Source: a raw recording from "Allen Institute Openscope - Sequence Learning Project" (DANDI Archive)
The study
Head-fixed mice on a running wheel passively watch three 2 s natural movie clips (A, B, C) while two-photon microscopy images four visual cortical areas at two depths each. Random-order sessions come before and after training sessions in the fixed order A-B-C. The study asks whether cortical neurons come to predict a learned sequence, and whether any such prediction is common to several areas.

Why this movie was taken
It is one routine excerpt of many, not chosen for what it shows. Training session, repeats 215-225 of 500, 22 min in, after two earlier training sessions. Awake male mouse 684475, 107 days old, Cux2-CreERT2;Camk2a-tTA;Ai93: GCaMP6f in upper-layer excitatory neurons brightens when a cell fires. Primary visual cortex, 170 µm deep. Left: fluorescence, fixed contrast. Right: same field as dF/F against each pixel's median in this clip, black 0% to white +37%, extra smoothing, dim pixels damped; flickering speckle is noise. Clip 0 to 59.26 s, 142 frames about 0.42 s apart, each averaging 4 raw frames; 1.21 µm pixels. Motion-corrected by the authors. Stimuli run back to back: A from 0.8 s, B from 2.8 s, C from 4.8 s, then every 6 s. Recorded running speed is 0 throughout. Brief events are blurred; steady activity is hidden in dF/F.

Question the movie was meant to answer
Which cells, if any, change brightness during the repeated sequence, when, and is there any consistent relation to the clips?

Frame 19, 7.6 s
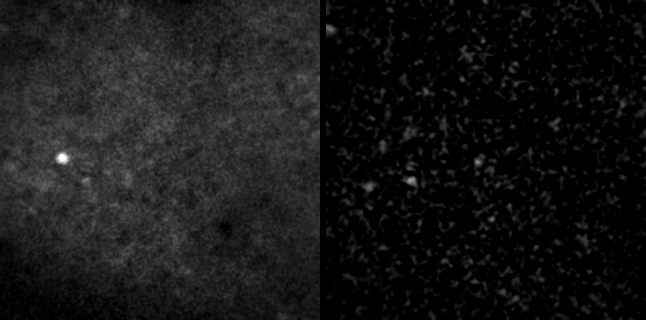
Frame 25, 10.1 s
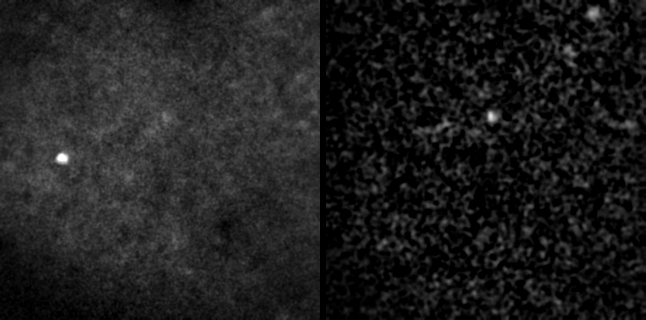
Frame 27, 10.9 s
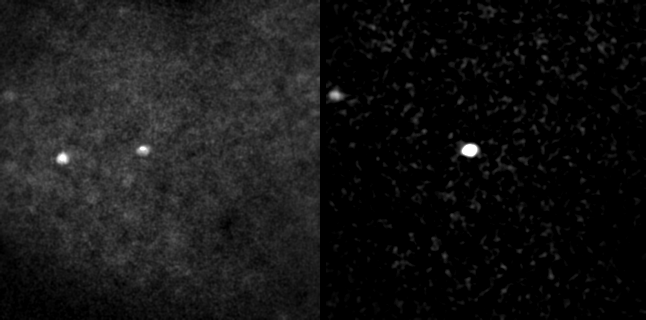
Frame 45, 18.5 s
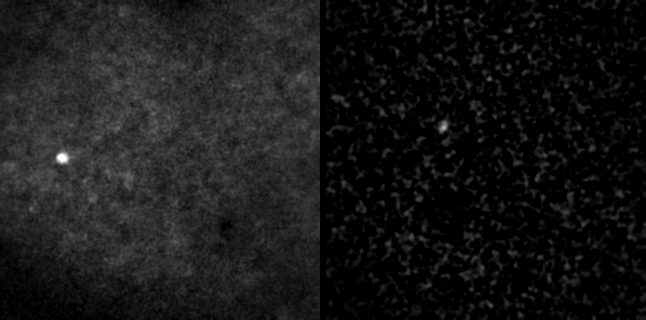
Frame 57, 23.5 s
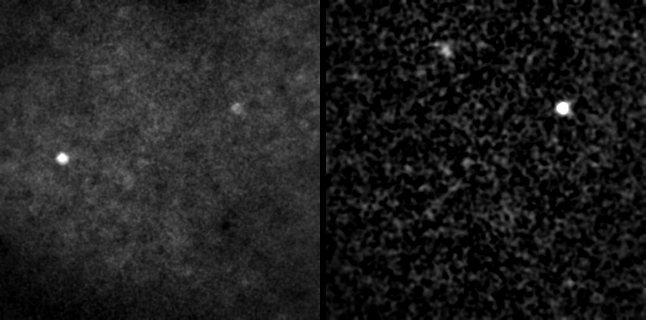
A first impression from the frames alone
The B-to-C neuron starts within about 0.1 s of B's end, so B's disappearance or the scene cut may drive it rather than B's content or a forecast of C. The 6 s cycle is not a whole number of frames, so successive passes sample the change at different phases. If labels mark the start of each 0.42 s average, those ending about 0.08 to 0.2 s after the change (10.5, 28.6, 34.5, 52.5 s) already show the cell raised. Those ending about 0.03 s before to 0.04 s after it (16.4, 40.3, 58.4 s) do not, although the cell fires in the next frame each time. Firing therefore seems to begin at the cut with little jitter, not gradually during late B. Anticipation would more naturally begin earlier or vary more. The summary says the pair fired after B in random order whatever followed, which also fits an offset or cut response gated by B's last image. Drive by B's last 100 ms or so, after normal cortical delay, remains possible. The bound is rough because V1 latency, indicator rise and label convention are each of similar size.

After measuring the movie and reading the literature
Neuron fires as clip B ends, whatever follows
In one mouse, a single visual-cortex neuron brightened within about 0.1 s of the end of clip B on 27 of 29 showings over three days, whatever came next; the timing hints that B's last images trigger it, but a reaction to B vanishing cannot be ruled out because B was never shown without a change after it.

The test that would settle cause, showing B with its last image held or truncated, does not exist in these movies, and the clock could not be independently calibrated. What follows concerns one neuron in one mouse.

The first reader saw that a central V1 neuron starts to brighten within about 0.1 s of B's end and suggested that B's disappearance may drive it. The timing is real. The cell fires at nine of ten B-ends here, and the named frames behave as described. It is found again in two more recordings of the mouse: 27 of 29 B-ends in all, and none of 60 ends of A, C or grey. In random order it fires at nine of nine B-ends, followed by grey six times, B twice, A once and C never. So C is not needed, and a forecast of C is an unnecessary idea, though one that runs after any B, or arose with training, is not excluded.

Because the cycle drifts across the 0.42 s frame grid, onset can be estimated below the frame interval. With labels at the start of each average, fluorescence begins 0.02-0.08 s before B ends. Vision takes about 66 ms to reach layer 2/3 and indicator lags firing, so a response to the cut should come after about +0.05 s, which fits worse in all three movies. This favours images in B's last 0.1-0.2 s, at about 60%.

Averaging is the main threat to that step. Events themselves are not produced by it, nor by dF/F, since I used recovered fluorescence. But the movie averages four raw frames, and each may be a brief sample anywhere within 0.105 s. If sampling is late, onset moves to between -0.02 and +0.03 s; with an instantaneous rise only 7 of 25 events then favour an onset before the cut over a cut-like one, against 20 of 25 under continuous averaging. Centred labels push the other way, to about -0.25 s. Stimulus times are rounded too. A B-specific offset or cut response therefore keeps about 32%.

Six of about 22 reliable V1 cells in three mice start within 0.1 s of B-to-C. This was noticed afterwards, and fits both a salient late-B event and a cut response with a clock error; in the other two mice B-to-C occurred only in fixed order.

No source paper was found. The nearest opened work (PMC8397750) shows brief, temporally precise, recurring episodes of V1 cells in a natural movie. What is left as new is small: one such episode sits at a clip's edge and persists whatever follows. Seen: timing, selectivity, successor-independence. Untested: mechanism, effect of training, generality.

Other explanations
1. B-specific offset or cut response (the first reader's idea), about 32%. For: tight locking; independence of successor; every B was followed by a change; the sampling case above; 6 of about 22 reliable V1 cells in three mice start within 0.1 s of B-to-C and none in the 0.1-0.4 s after a change, as a cut response with a clock error near 0.1 s would. That cluster is post hoc (binomial p 0.018 for closeness to any change) and a salient late-B event would also give it. Against: apparent onset before the visual delay allows; silence at 60 of 60 other ends, so it must be gated by B's last image.
2. Forecast of C, about 4%. For: a learned forecast could run after any B, and no pre-training movie was available. Against: it fires with the same fitted onset in random order (8 of 8 fitted B-ends, C following none) and is not needed.
3. Onset of C: under 1%; it fired at 9 of 9 B-ends not followed by C.
4. Motion, bleaching or bleed-through: about 1%.
5. Time elapsed since B's onset or slow integration of B: the remaining few per cent; not testable, since every B lasted 2 s.

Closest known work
Nearest: PMC8397750 (opened, passages): V1 cells of awake mice show sparse episodes, precise in time within a repeated natural movie and stable in time over weeks. Same: a brief time-locked episode recurring across days. Differs: a 30 s movie without cuts, so no clip-end test.
PMC10619982 (opened, passages): most V1 cells have short movie-fields, median 157 ms. Same: a brief field in a movie. Differs: spike recordings, no A-B-C clips.
PMC10849505 (opened, passages): L2/3 V1 sequence learning; a subpopulation active about 300 ms after grey onset and another ramping toward the next sequence even before training; uses about 66 ms delay. Differs: short static images.
PMC8060029 (opened, passages): spike-to-GCaMP6 relation including Cux2-f mice; no numeric rise constant was obtained.
PMC10192216 (opened, passages): another OpenScope dataset, shared clock recording; nothing on this label convention.
Left as new: only that one such episode lies at a clip's edge and persists whatever follows.

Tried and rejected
Clock calibration on grey-to-clip neuropil: too noisy, no sharp edge.
Calibration on other cells: no reliable cells start just after A-to-B or C-to-A; the only cluster is at B-to-C, so it is not independent of late B.
Longer firing (0.15-0.3 s): worse fit, earlier onset.
Raw-frame sampling inside the volume: can move onset by about 0.1 s and weakens the case against a cut response; I lowered late-B from 70% to 60% for it.
Amplitude by successor: peaks 19-26 before grey (5 events), 27 and 10 before B, 19 before A; too few to compare. The weakest followed an immediately preceding B, also in the partner, one run only.
PM: no comparable cell in the one movie.

